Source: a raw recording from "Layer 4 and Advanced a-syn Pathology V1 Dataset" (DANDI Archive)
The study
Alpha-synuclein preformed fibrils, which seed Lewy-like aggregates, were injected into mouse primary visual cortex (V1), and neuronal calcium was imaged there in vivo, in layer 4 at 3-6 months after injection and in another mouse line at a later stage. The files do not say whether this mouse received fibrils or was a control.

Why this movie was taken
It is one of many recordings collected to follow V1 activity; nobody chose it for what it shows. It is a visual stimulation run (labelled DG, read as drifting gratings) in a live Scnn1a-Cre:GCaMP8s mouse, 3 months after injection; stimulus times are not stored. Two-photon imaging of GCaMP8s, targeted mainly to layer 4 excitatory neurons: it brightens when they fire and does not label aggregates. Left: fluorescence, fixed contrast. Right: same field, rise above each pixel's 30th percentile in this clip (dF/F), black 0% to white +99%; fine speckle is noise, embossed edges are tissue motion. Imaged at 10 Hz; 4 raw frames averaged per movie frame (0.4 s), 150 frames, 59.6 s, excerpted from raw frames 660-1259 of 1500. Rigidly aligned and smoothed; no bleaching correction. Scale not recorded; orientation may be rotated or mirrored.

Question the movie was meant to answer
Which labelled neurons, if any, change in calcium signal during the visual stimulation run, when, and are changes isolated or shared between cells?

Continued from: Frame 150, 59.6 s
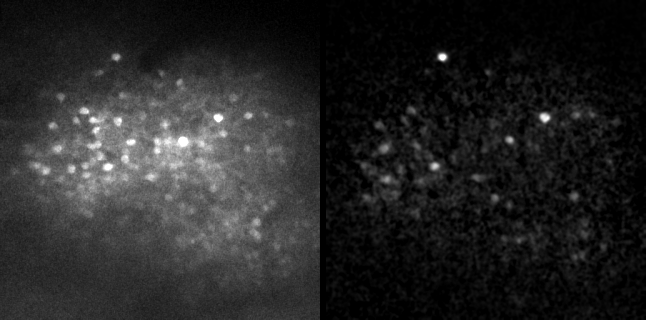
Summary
Layer 4 excitatory neurons in V1 combine thalamic input with local excitation and inhibition. Spiking admits calcium, and GCaMP8s reports it. Through the minute, small, changing sets of scattered neurons were active among mostly quiet neighbours, and the same cells returned repeatedly. Four cells fired around 7.6 s and wound down by 9.6 s. The strongest of them fired again from about 10.8 to 16.4 s, and two of the other three rejoined near 13.2 s and 16.8 s. From 20.8 to 29.6 s an outermost neuron dominated while its neighbour fired in bouts, the last near 36.8 s. Distant cells came on within 0.4 s of each other at 37.2-37.6 s, and two touching somata then overlapped before near silence at 40.4 s. Wider recruitment followed at 43.2-45.2 s, then separate bouts to the end. The outermost neuron took part throughout, surging again at 43.2, 50.4, 54.8 and 58.0 s. A field-wide glow came and went. Pooled neuropil and out-of-focus activity probably caused much of it, with tissue movement adding at times, so weak signals during it are uncertain.

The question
Partly answered. A minority of labelled neurons clearly changed: of the 89 most distinct somata, 24 rose at least 35 percentage points (dF/F) above their immediate surroundings for 0.8 s or more, never more than six at once, though movement may inflate a few. Isolated changes are clear at 11.6 s (one neuron dominant) and 50.8 s (the outermost cell). Partial sharing is clear at 7.6, 13.2-16.8 and 38.4 s, when several separate somata were bright together with different onsets or decays. I saw no population-wide burst of somata. The glow, up to about a third above baseline, is a change shared by nearly the whole field, but it cannot be assigned to particular cells. Several of the strongest signals persisted or grew as it collapsed (13.2, 38.4, 59.2-59.6 s). The movie cannot say which were grating responses, because stimulus times are missing, or whether fibrils had any effect.

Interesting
1. One group partly re-formed: three of the four cells active at 7.6 s fired together again at 13.2 s, without the one that had led. The outermost neuron also kept returning, at 43.2, 50.4, 54.8 and 58.0 s, with unequal gaps. Shared tuning to a repeated grating or a spontaneous ensemble could explain the group. I am confident the cells are the same, not of the cause. Stimulus timestamps, many repeats and blank-screen recordings would test it.

2. Neighbours took turns: one touching soma joined the other late (38.8 s), and a close pair traded the lead (46.0-49.2 s). This could reflect different tuning or phase preference, or local inhibition. I am moderately sure, given movement and spill-over light. Faster imaging with spill-over correction, tuning curves and single-cell optogenetic stimulation could separate these.

3. In the glow, many somata looked dark but rarely lost brightness; they brightened less than the tissue around them. That fits quiet cells in active neuropil, which in other work is visually driven and coherent over at least 200 micrometres (PMC5519560). The glow scaled with local fluorescence, which argues against an even wash of screen light. Glows of similar size occur in other recordings of this dataset, including a spontaneous run. Small displacements at 20.8, 36.8, 44.4 and 58.4 s show that movement contributes, and axial shifts of several micrometres are known in behaving mice (PMC7318612). Confidence in neuropil is moderate. Running and pupil tracking, with a calcium-insensitive structural marker, would test it.

